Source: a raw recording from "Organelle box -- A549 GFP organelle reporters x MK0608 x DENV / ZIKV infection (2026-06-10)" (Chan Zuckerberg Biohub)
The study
Live A549 human lung adenocarcinoma cells, each well with one GFP organelle marker and one mCherry virus reporter, are filmed with or without dengue or Zika virus, and with MK-0608 (a chemical inhibitor of viral genome replication) or its solvent DMSO.

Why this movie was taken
It is one field of well D1 (dengue virus plus 30 µM MK-0608), one of 16 fields; companion wells are dengue with DMSO, and uninfected with drug or DMSO. Top left: GFP-SEC61B (endoplasmic reticulum). Top right: label-free phase, one plane. Bottom left: mCherry pAL40, a dengue infection sensor; from general knowledge, not the record, such sensors sit on the ER and move to the nucleus when cut by the viral protease. Bottom right: merge, GFP green, mCherry magenta. Four frames at 0, 6, 12 and 18 h after the first, which came a few hours after virus was added; dose not given. 0.352 µm per pixel. GFP is a maximum projection that may miss part of the cell depth. Gamma 0.7, fixed contrast, bright parts can saturate; bleaching, drift and focus are uncorrected. Cells can move, divide or detach unseen between frames; fields may overlap.

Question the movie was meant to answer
With dengue virus and MK-0608 present, what do the sensor signal, the ER marker and the cells do over 18 h?

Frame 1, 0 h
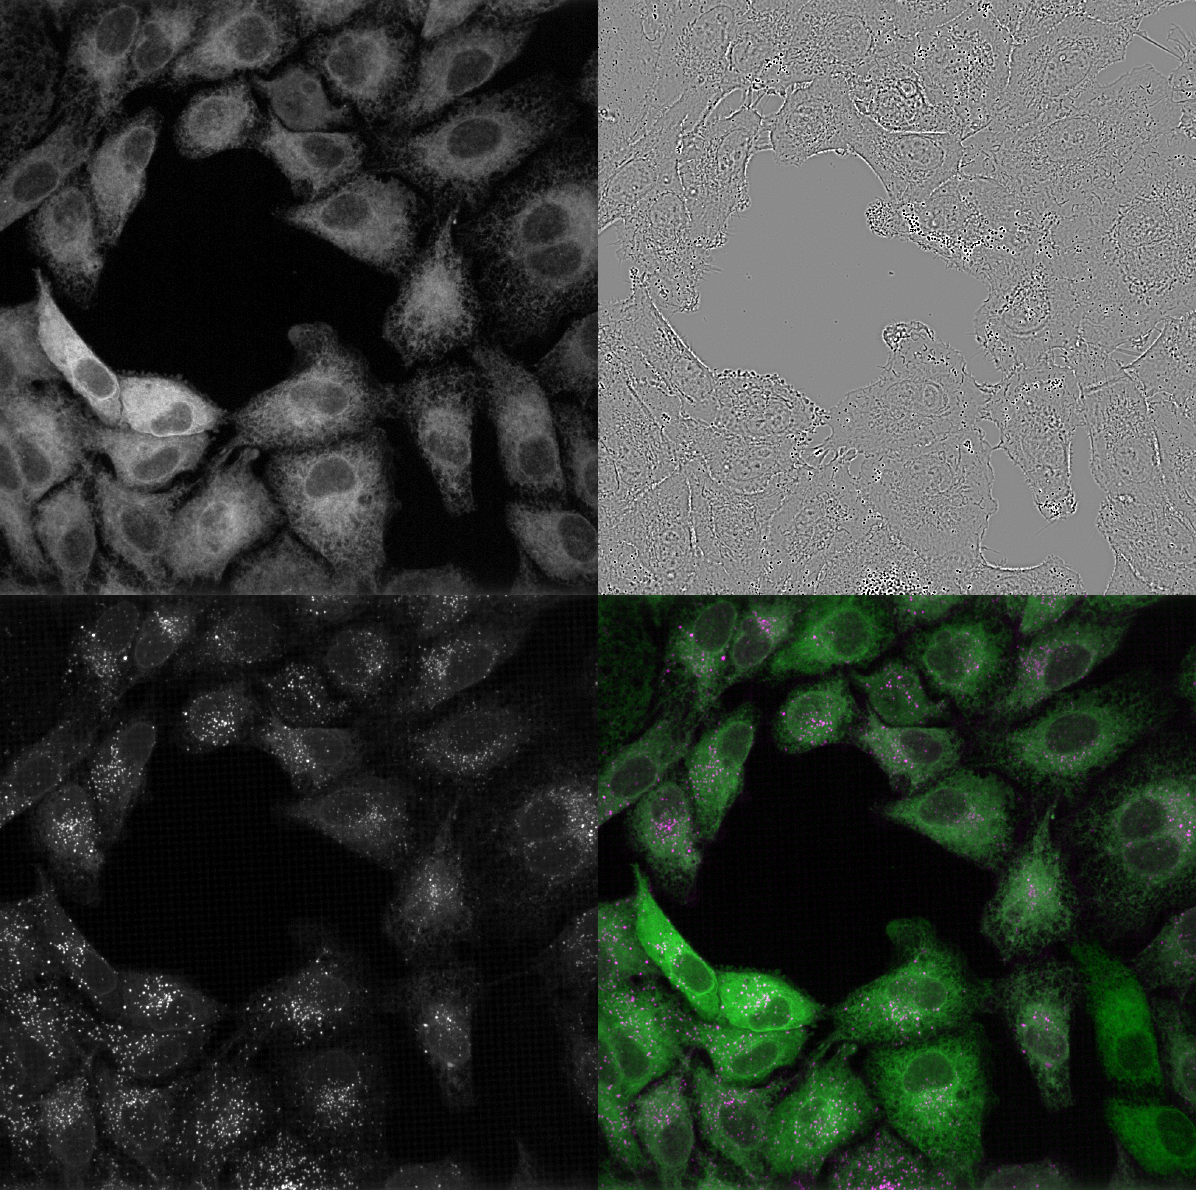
These A549 lung carcinoma cells carry two reporters on the membrane system that dengue virus uses. SEC61B belongs to the ER translocon, so GFP-SEC61B outlines the nuclear envelope and ER network. From other work, the dengue genome is translated at the ER into a polyprotein, which the viral NS2B-NS3 protease helps cut, and the polymerase NS5 then copies the genome on remodelled ER membranes. The pAL40 sensor presumably releases mCherry to the nucleus when that protease cuts it. MK-0608, a nucleoside analogue, should block genome copying but not translation of incoming genomes, so the test is whether enough protease builds up to trip the sensor.

A few hours after virus addition, the cells look uninfected or too early to tell. The ER is a fine peripheral mesh with smooth nuclear rims, and no nucleus stands out with mCherry. The sensor instead shows a faint ER-like haze plus many juxtanuclear puncta, probably mCherry persisting in lysosomes after protein turnover, though sensor aggregates are possible. Expression varies: two adjacent cells are rich in SEC61B, while two GFP-positive cells near the lower right show almost no sensor and could hardly report infection. The cells are flat and spread around an open gap, with ruffled margins suggesting motility.

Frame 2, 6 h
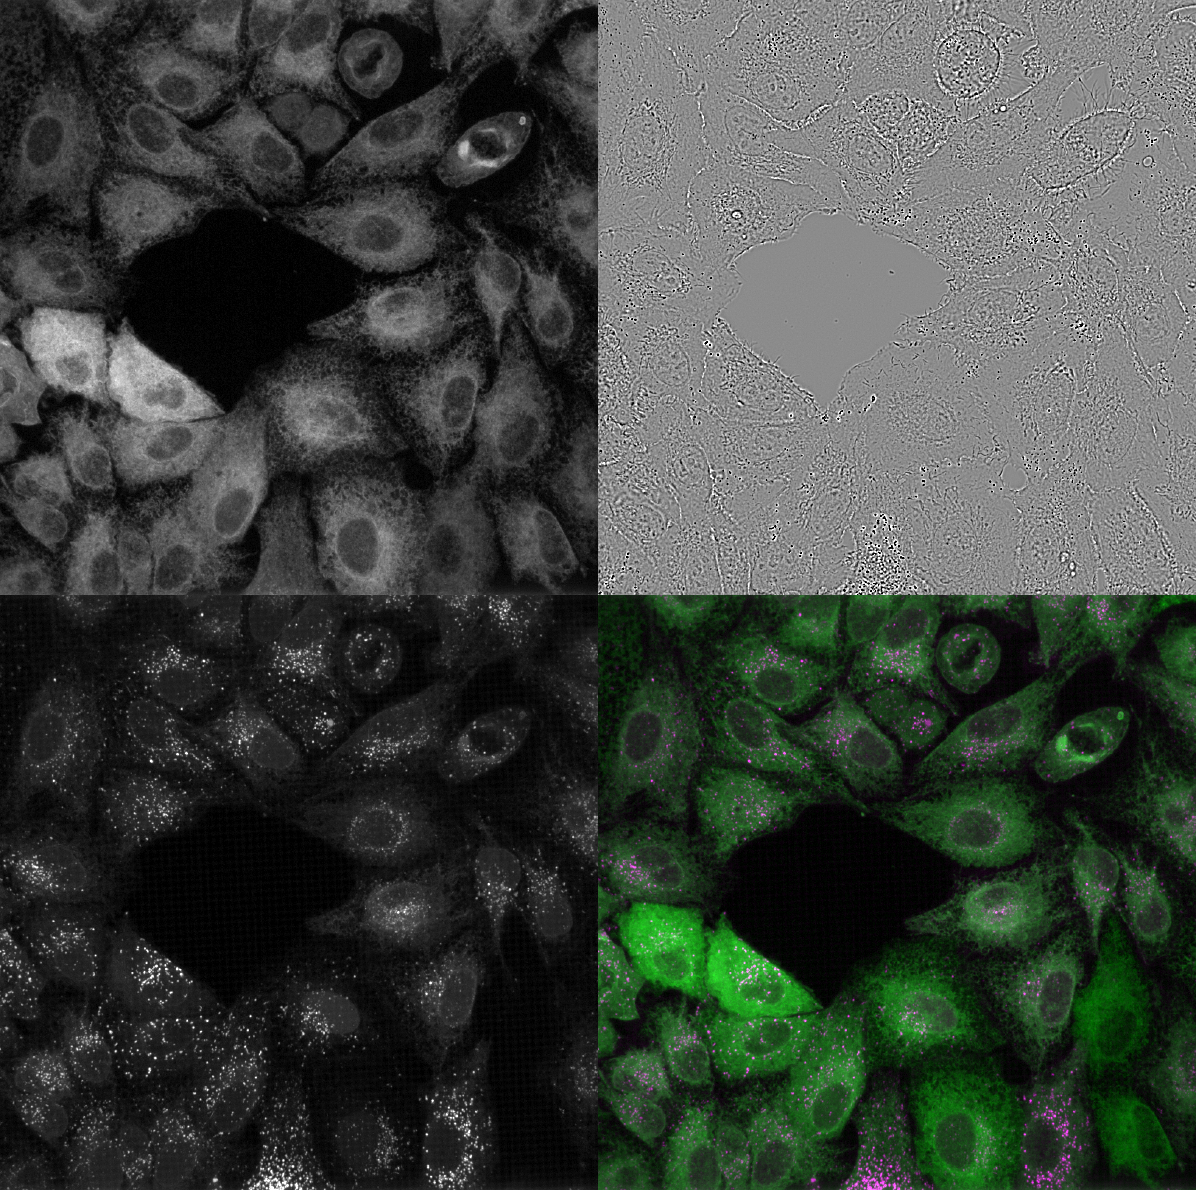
The cells are still healthy enough to migrate and divide, and almost none shows viral protease activity. Cells around the gap have spread into it, shrinking it to roughly half its area, and the smaller opening near the lower right is largely covered.

Three sites suggest division. Above the gap, a single SEC61B-poor cell has been replaced by two rounded, touching cells, probably its daughters. Near the top, one cell has rounded up with its ER pushed into a peripheral shell around a marker-poor centre, most likely mitosis. At upper right, another has narrowed on retraction fibres, with SEC61B heaped around a centre that is darker than the cytoplasm in both markers. Dengue-remodelled ER could look dense too, but this is more likely a second mitosis, with chromosomes excluding the ER; oval cells like it occur in the uninfected wells.

Sensor puncta remain juxtanuclear, and the sensor haze is as strong as before. One nucleus just below the gap is evenly filled, at about 1.6 times the mCherry of other nuclei, and is the best candidate for early cleavage. Dengue fields given only DMSO already hold many filled nuclei at this hour, whereas uninfected fields show none that clearly fill. Scarce cleavage here therefore fits MK-0608 holding back viral amplification.

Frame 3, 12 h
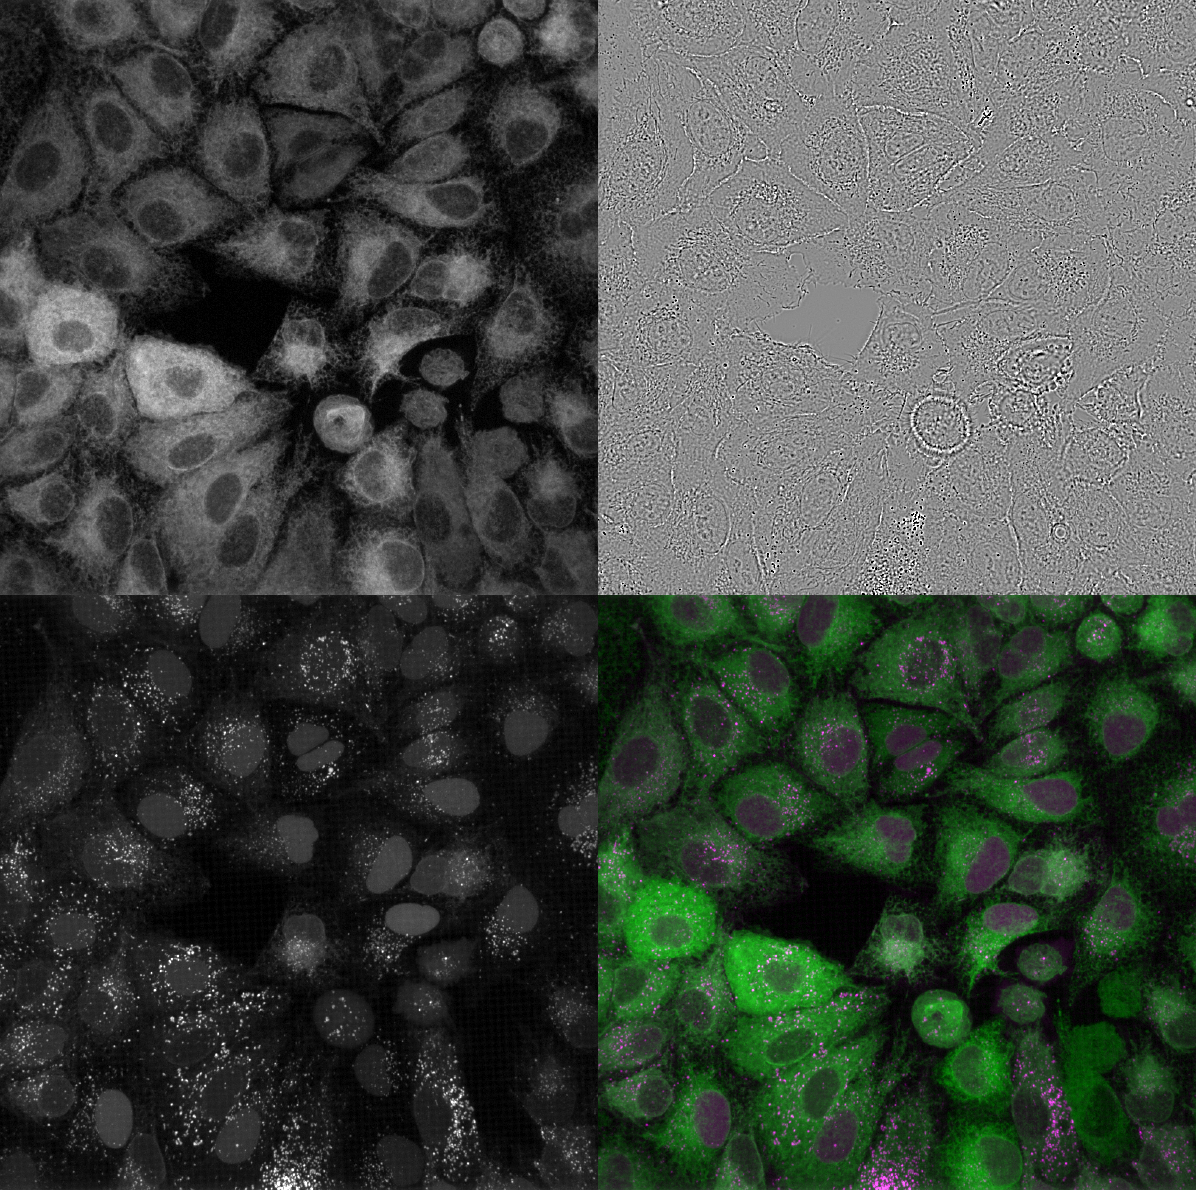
Viral protease now appears active in about half of the cells: roughly 23 of 41 nuclei hold at least twice the mCherry of the nearby cytoplasm, as expected if NS2B-NS3 has cut the sensor from the ER. In uninfected fields, with drug or solvent, nuclei do not visibly fill, so the release depends on virus. Dengue fields given DMSO are well ahead, with nearly all nuclei filled about twice as brightly and the ER haze of the sensor largely gone, whereas here the haze persists. MK-0608 therefore seems to delay and weaken cleavage without preventing it. Incoming genomes may supply enough protease without being copied, or the drug may block copying only partly.

The response is uneven. The SEC61B-rich pair has filled moderately, like the typical positive cell, while several neighbours still match their cytoplasm, perhaps reflecting differences in viral dose or timing. The SEC61B-poor pair above the gap holds two nuclei filled alike.

Most positive cells keep a spread ER mesh. A few gather SEC61B beside the nucleus, including the cell with one of the brightest nuclei, but across cells this gathering does not follow nuclear mCherry. The dense juxtanuclear ER masses that dominate dengue-DMSO fields at this hour are largely absent.

Cells keep closing the gap, now perhaps a quarter of its 6 h area. One rounded cell below it is probably mitotic, and two small rounded neighbours may be recent daughters or stressed cells; widespread death is not evident.

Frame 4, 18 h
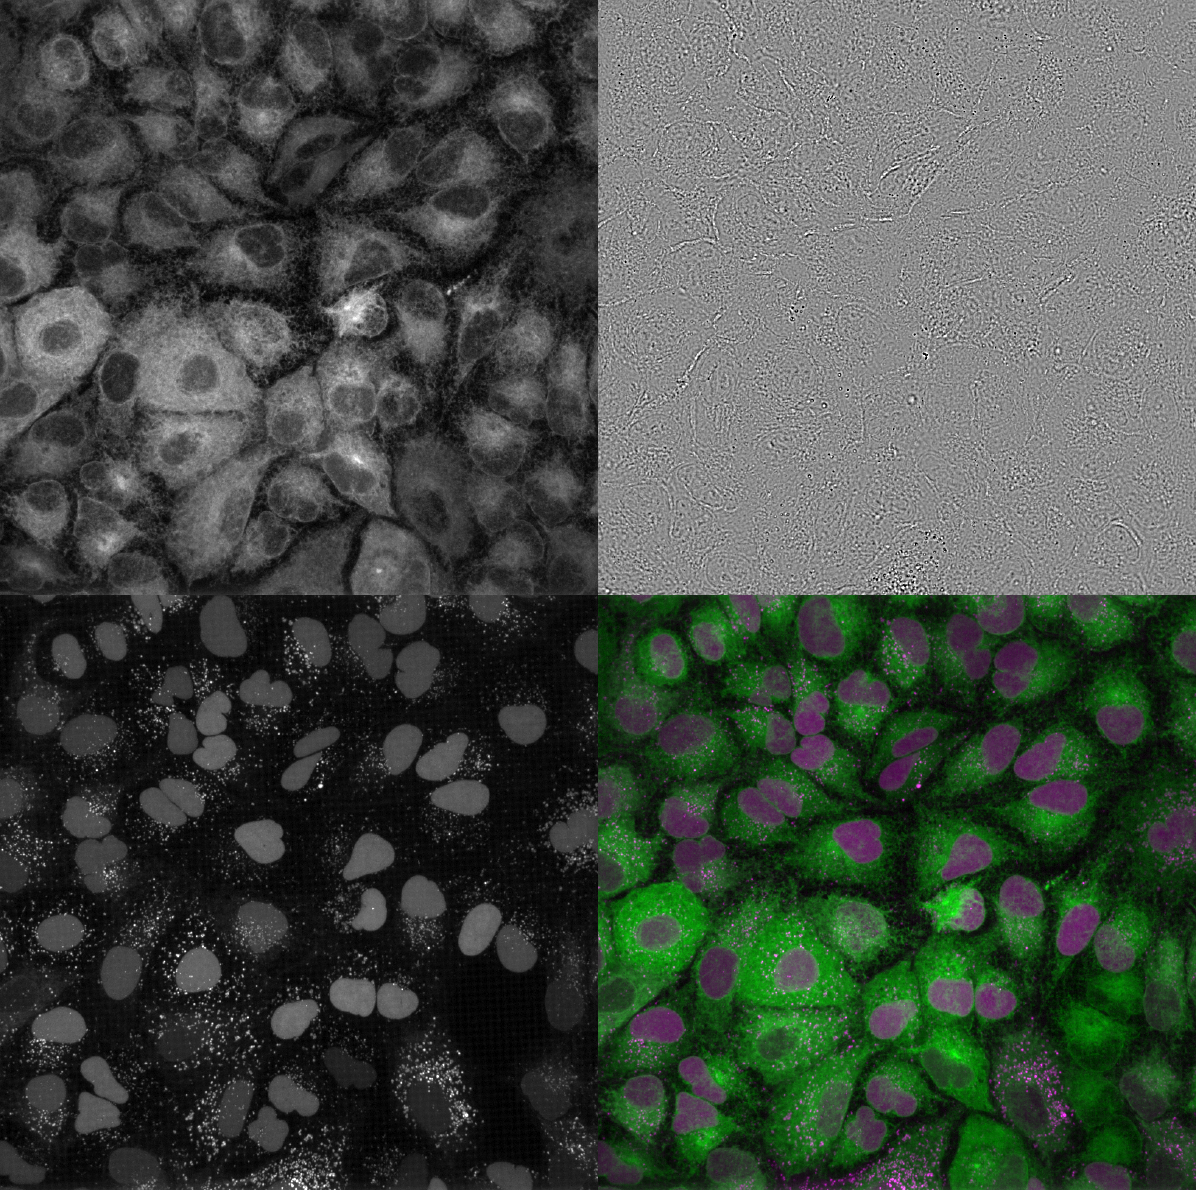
Sensor cleavage has spread and deepened: nearly all measurable nuclei are now mCherry-filled, about twice as bright as at 12 h, including those of the SEC61B-rich pair. The diffuse sensor haze around them has fallen by nearly half, so the ER-bound pool itself is being used up. The haze does not fall in uninfected fields, so bleaching alone cannot explain it. Perinuclear puncta dim a little, but they dim in uninfected fields too, and puncta-rich cells are no less filled than others. A few nuclei remain weak, and sensor-poor cells cannot report.

The ER changes far less. Some positive cells gather SEC61B beside an indented nucleus, most strikingly in a small contracted cell with a crescent nucleus. Such cells also occur in uninfected fields, where lobed nuclei are common, and gathering still does not follow nuclear mCherry between cells. In dengue fields given DMSO most cells hold a dense juxtanuclear SEC61B mass; here dense ER covers roughly a quarter as much area and stays close to the uninfected level. In HeLa cells, Zika virus concentrates ER into similar perinuclear replication compartments [PMC10754076]. With MK-0608, protease activity thus seems to have largely caught up while that remodelling has not, as expected if few new genomes add viral protein.

Cells have sealed the gap into a crowded layer. The rounded cells are gone, and two adjacent, matching nuclei near the 12 h rounded cell, among the brightest in the field, may be its daughters; widespread death is still not evident.

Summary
Dengue genomes are translated at the ER, where the NS2B-NS3 protease should free mCherry from the pAL40 sensor to enter the nucleus; MK-0608 should block genome copying but not that first translation. At 0 h GFP-SEC61B marked a fine ER mesh, and the sensor gave an ER-like haze with juxtanuclear puncta but no filled nucleus. By 6 h cells had spread into the gap and several were probably dividing, while only one nucleus looked mCherry-enriched. By 12 h about half of the nuclei were filled, and by 18 h nearly all, about twice as bright, as the ER haze fell by nearly half. The ER stayed mostly reticular, with only some cells gathering SEC61B beside the nucleus. Cells sealed the gap into a crowded layer without widespread death, so infection did not stop migration.

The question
Largely answered for the fields compared. With virus and MK-0608, the sensor fills few nuclei at 6 h, about half at 12 h and nearly all by 18 h. Uninfected fields with drug or solvent never visibly fill, so the signal depends on virus. Two dengue-DMSO fields hold 33 and 16 filled nuclei at 6 h and nearly all by 12 h, so the drug delays cleavage by roughly six hours rather than preventing it; a second drug-treated field agrees. The ER differs more: dense SEC61B covers 10 to 13% of dengue-DMSO fields at 18 h, about 3% with drug and about 2% uninfected. The movie cannot tell whether the late cleavage comes from translation of incoming genomes or from incomplete inhibition, because nuclear mCherry accumulates. There is one well per condition, and cell density differs between fields.

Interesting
1. MK-0608 separates two outcomes of infection. At 18 h nuclear mCherry nears the dengue-DMSO level (0.18 against 0.23-0.24 in relative units), yet ER condensation stays near uninfected. Protease is an enzyme, so a little can cut much sensor, whereas remodelling probably needs bulk viral protein: Zika NS1-NS4B can cluster ER without the polymerase [PMC10754076]. Moderate confidence in the pattern, low in the cause. Test by measuring NS3 and double-stranded RNA per cell across drug doses.

2. The sensor records a delay more than a block. In another dengue reporter, nuclear signal began about 8 h after infection [PMC9640912], and the same compound kept most activity against Zika when added up to about 10 h [PMC4862633]. Signal emerging here mainly after 6 h of filming could be slow accumulation from incoming genomes or escape. Moderate confidence in the delay. Test with a replication-dead genome and frequent imaging.

3. Sensor-positive cells may still divide. The rounded cell at 12 h holds diffuse mCherry, as if released at nuclear envelope breakdown, whereas those at 6 h, like mitotic cells in uninfected fields, have dark centres. A bright, matching nuclear pair lies near its place at 18 h. Low to moderate confidence, since frames are 6 h apart. Test with ten-minute imaging and DNA and membrane markers.

